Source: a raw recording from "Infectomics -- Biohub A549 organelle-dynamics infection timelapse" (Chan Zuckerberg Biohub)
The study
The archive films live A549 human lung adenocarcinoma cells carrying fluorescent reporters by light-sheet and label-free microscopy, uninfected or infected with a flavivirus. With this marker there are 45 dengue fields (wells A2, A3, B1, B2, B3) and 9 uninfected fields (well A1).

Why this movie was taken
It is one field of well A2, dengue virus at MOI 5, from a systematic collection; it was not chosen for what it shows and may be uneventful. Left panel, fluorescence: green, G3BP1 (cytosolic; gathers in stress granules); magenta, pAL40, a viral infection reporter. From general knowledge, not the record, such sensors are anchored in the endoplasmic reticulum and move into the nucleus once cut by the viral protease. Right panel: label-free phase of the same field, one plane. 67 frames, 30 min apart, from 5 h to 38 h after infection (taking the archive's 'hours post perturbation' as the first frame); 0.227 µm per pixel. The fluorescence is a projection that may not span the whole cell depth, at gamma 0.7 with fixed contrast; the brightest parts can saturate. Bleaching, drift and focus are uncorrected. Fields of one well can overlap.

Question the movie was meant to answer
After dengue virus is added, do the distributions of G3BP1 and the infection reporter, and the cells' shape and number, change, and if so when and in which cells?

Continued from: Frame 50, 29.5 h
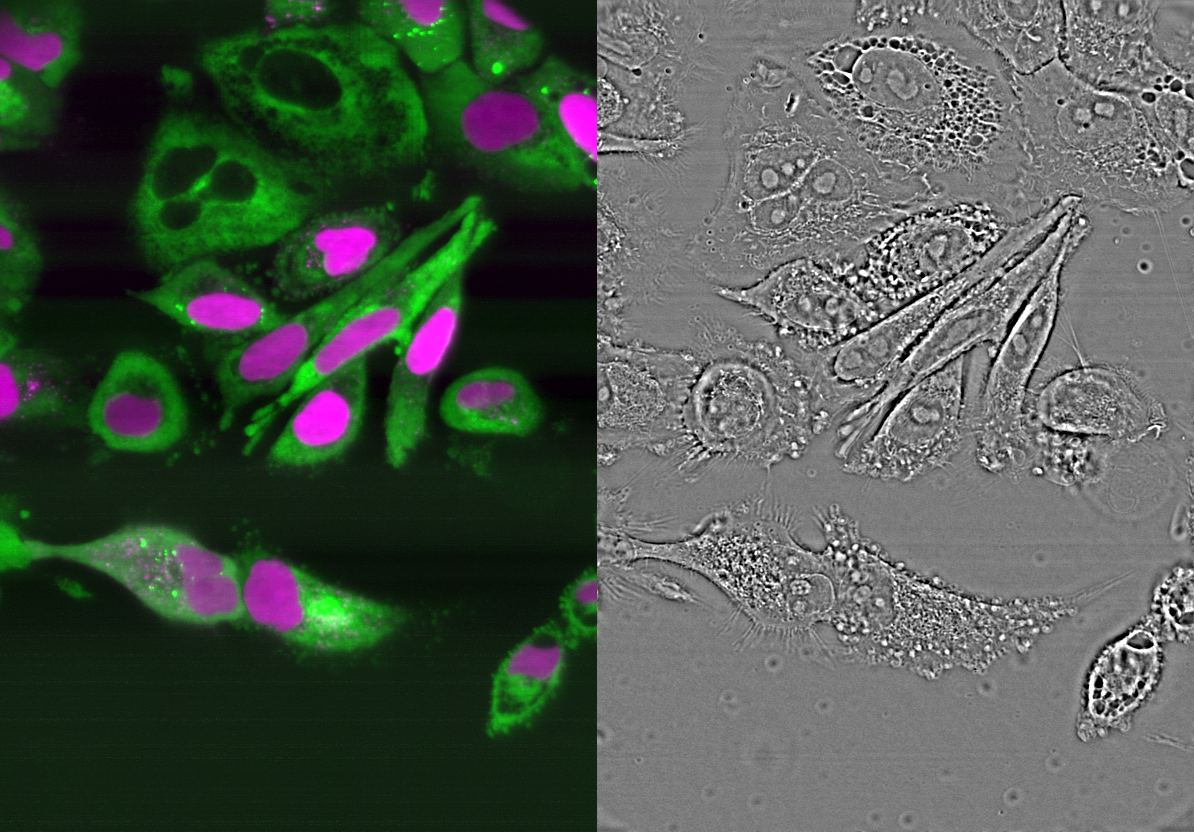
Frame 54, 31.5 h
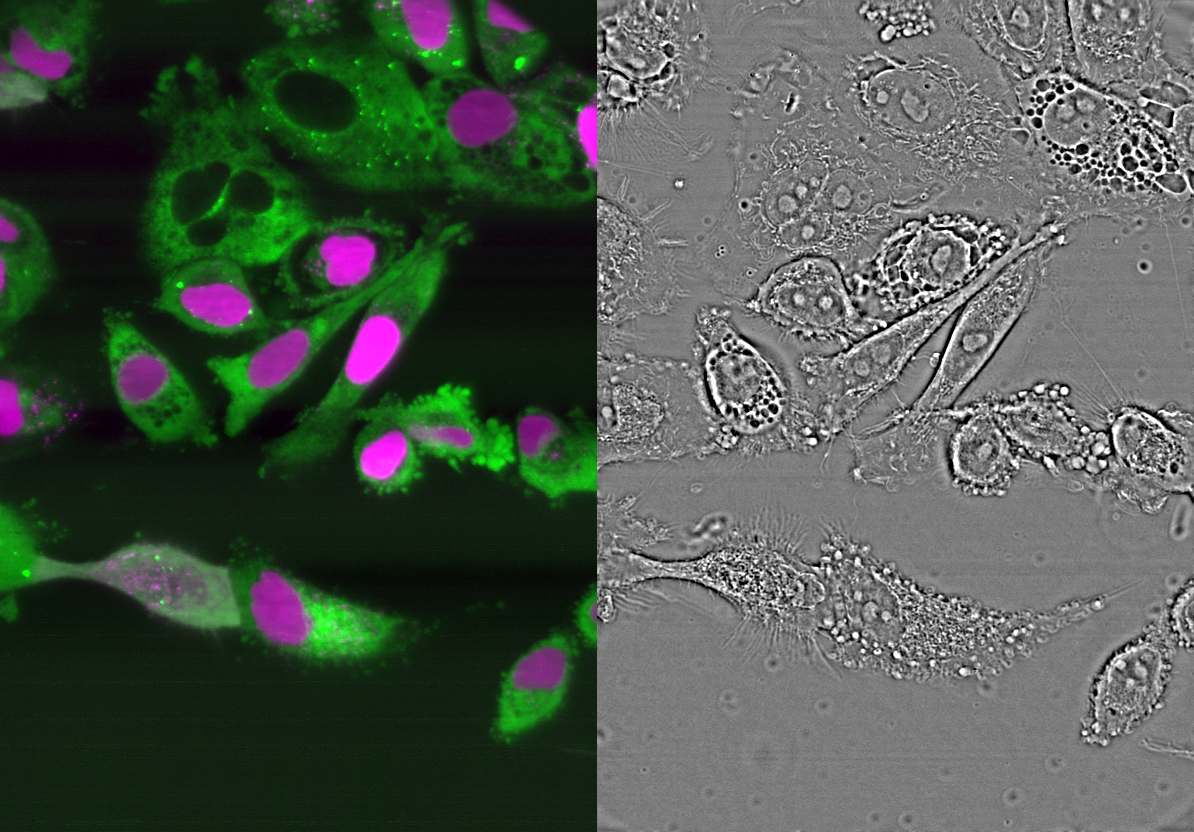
Vacuolation proves reversible and coincides with G3BP1 condensation in the large, sensor-poor upper cell. Its G3BP1-free vacuoles are prominent through 30.5 h, shrink at 31 h and are nearly gone by 31.5 h, as many small G3BP1 foci appear. Membrane or osmotic stress could drive both, but infection cannot be judged here. Vacuoles also shrink in the lower-right cell but enlarge in the sensor-positive cell beside the upper one and in the compact cell at left, so this is not synchronous.

In the lower pair, the left cell's nuclear barrier fails between 30 and 30.5 h: sensor disperses and G3BP1 is no longer clearly excluded from the nucleus. The cell stays spread, so late damage is likelier than mitosis, and its earlier partial recovery did not last.

Among the aligned cells, the bright-nucleus right one rounds by 30 h. Its G3BP1-rich neighbour pulls free, crosses over and contracts into blebs by 31 h, with a narrowed, dimmer nucleus, probably early apoptosis. Both still retain nuclear sensor.

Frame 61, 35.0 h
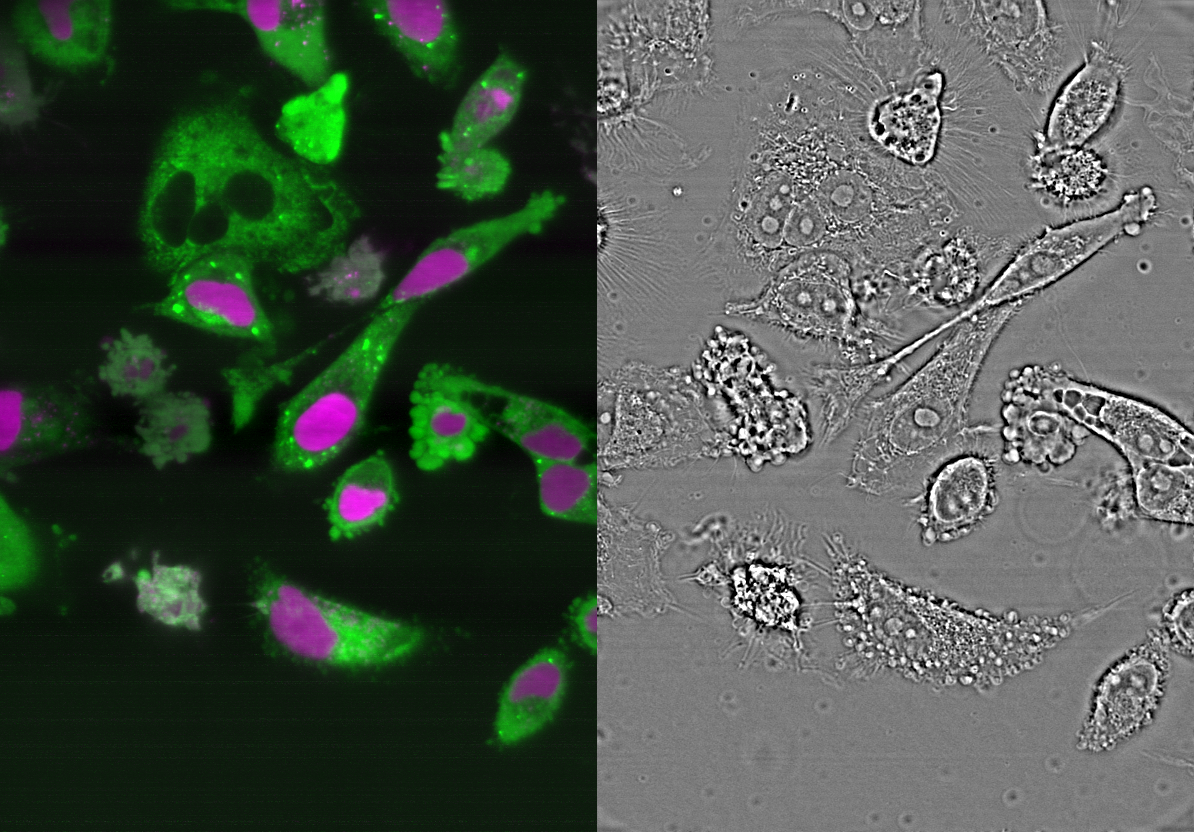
Damage turns into a run of cell deaths, with most collapses taking 30 minutes or less. The vacuolated, sensor-positive cell with the notched nucleus shrinks and blebs by 33 h, then its sensor disperses, fitting apoptosis. The left cell of the lower pair fragments by 34.5 h, about four hours after its nuclear barrier failed. The large-nucleus cell beside the upper one clears its vacuoles by 33 h yet collapses by 34.5 h, so reversible vacuolation is not lasting recovery. The sensor-poor upper cell loses its G3BP1 foci by 34.5 h, then contracts to an angular body without a visible nucleus; death is likely, though mitotic rounding is possible.

Vacuoles are not decisive either: the compact left cell rounds by 34 h, dispersing its sensor, and has probably divided into two blebby daughters by 35 h.

G3BP1 bodies enlarge beneath the multinucleate cell, and foci newly appear in the brightest aligned cell at 35 h, consistent with continuing translational stress. The previously blebbing neighbour persists with a shrunken, sensor-positive nucleus.

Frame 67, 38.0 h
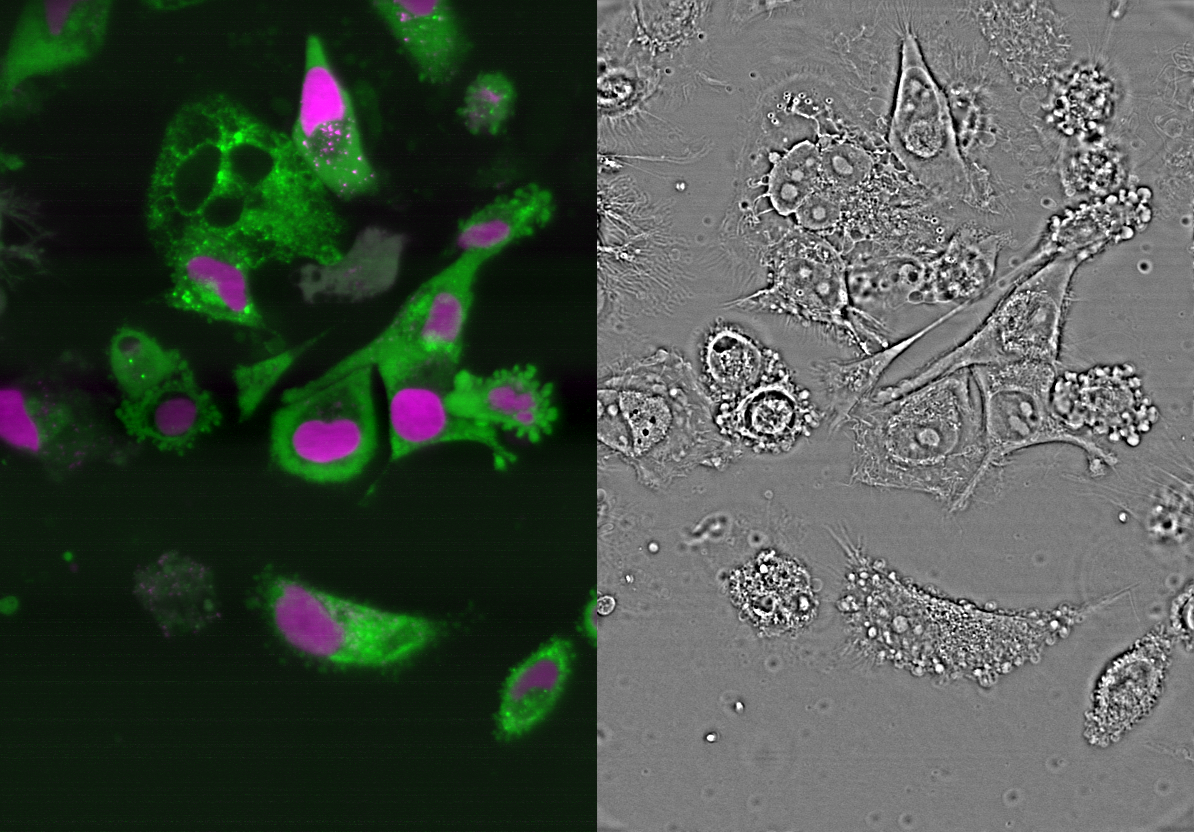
By the end of the movie, granules, blebbing and death have separated into different cell fates. The brightest aligned cell strengthens its G3BP1 foci at 35.5 h, then clears them by 36.5 h and stays spread with intact nuclear sensor, so condensation can resolve without imminent death. Its elongated neighbour contracts into blebs by 35.5 h, leaving behind a nucleus-free, G3BP1-containing trailing fragment joined to it by a thin tether. The nucleated part re-extends somewhat and keeps its sensor, but is still blebbing at 38 h, so blebbing is not immediately fatal although recovery is not shown. The compact bright-nucleus cell below also spreads again.

Other cells do not recover. The sensor-poor upper cell becomes a smooth ball, then fades without daughters, so death is now far likelier than mitosis. The fragmented left cell of the lower pair swells, then loses both reporters by 36 h, fitting membrane rupture. At upper right, a sensor-positive cell spread at 37.5 h collapses by 38 h. The probable daughters at left stay blebby, and the upper loses most nuclear sensor.

The multinucleate cell retracts as its G3BP1 forms a coarse network, probably squeezed between vacuoles; lacking sensor, it cannot reveal whether infection is responsible.

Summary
These A549 cells report two linked processes. If pAL40 works as such sensors usually do, dengue protease releases it from the ER to enter the nucleus, while G3BP1 condenses when translation initiation stalls. At 5 h the sensor was mainly cytoplasmic and G3BP1 dispersed. Nuclear sensor crept up before 7.5 h in the left cell of the lower pair, rose convincingly in that pair at 8–9 h, spread through several cells by 12 h, and was strong in the late-responding triangular cell by 15.5 h. Sensor-positive cells kept dividing from about 15 h, losing nuclear sensor at mitosis and regaining it in daughters. G3BP1 foci appeared in a few cells from 14 h, then dissolved, recurred or became perinuclear masses. Early deaths were scattered: one cell collapsed at 13 h, and the right-hand G3BP1-rich cell died at 28 h after a granule episode lasting about three hours. Vacuoles, blebs and deaths accumulated from 29 to 38 h, yet several sensor-positive cells stayed spread, so high nuclear sensor did not set one fate.

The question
Largely yes for the infection reporter, which clearly redistributes: compare 5 h with 12 and 21.5 h, when bright nuclei still exclude G3BP1. In two uninfected fields of the same experiment, nuclei stayed dim throughout and the sensor faded, while another dengue well showed the same nuclear rise between 9 and 12 h, so the change belongs to the infected wells and not to time or light alone. G3BP1 changes later and in fewer cells, as at 15.5, 25 and 27 h; no comparable granules stood out in the uninfected frames sampled, but late G3BP1 foci and perinuclear masses recurred in the other dengue well. Shape changes become widespread late, with vacuoles from 29 h and blebbed or collapsed cells by 38 h. Uninfected cells also occasionally blebbed or died, so single deaths cannot be assigned to dengue. Cell number has no simple trend, because divisions, migration and a 13 µm shift of the view at 25–25.5 h add cells while deaths and departures remove them. Sensor-poor cells cannot report infection, and sensor expression and cell thickness affect the readout; all uninfected fields should be scored for granules, vacuoles and deaths.

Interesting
1. Sensor-positive cells divide, and their daughters refill with nuclear sensor within about an hour (16–25 h). Protease activity may thus precede any cell-cycle block, and the daughters may inherit cleaved sensor. The redistribution is clear and absent from the uninfected fields examined; infection of each dividing cell is probable. Tracking lineages with a cleavage-resistant sensor and staining for viral protein would test this.

2. G3BP1 condensation is episodic and differs between cells. The right-hand G3BP1-rich cell forms small foci at about 16.5–18 h, which give way to a perinuclear mass, then holds granules from 24.5 h almost until death; the brightest aligned cell clears its foci by 36.5 h without dying, while the right cell of the lower pair holds a perinuclear mass for hours. In dengue-infected A549 cells, PKR-dependent eIF2α phosphorylation begins after 12 h and peaks at 24 h [PMC10653888], which fits this timing, yet earlier work found stress granules absent during dengue infection [PMC6613768]. Stress granules and G3BP1 near replication sites may both occur. The dynamics are clear, their identity uncertain. Staining for eIF3, dsRNA and NS3, plus PKR loss, would help.

3. The G3BP1-bright, sensor-poor cell probably missegregates at 11 h. Its multinucleate product is still present at 38 h, while the apparently anucleate one collapses by 25 h. This could reveal how long cytoplasm survives without new transcription; moderate confidence. DNA-labelled volumes and uninfected enucleated cells would test it.

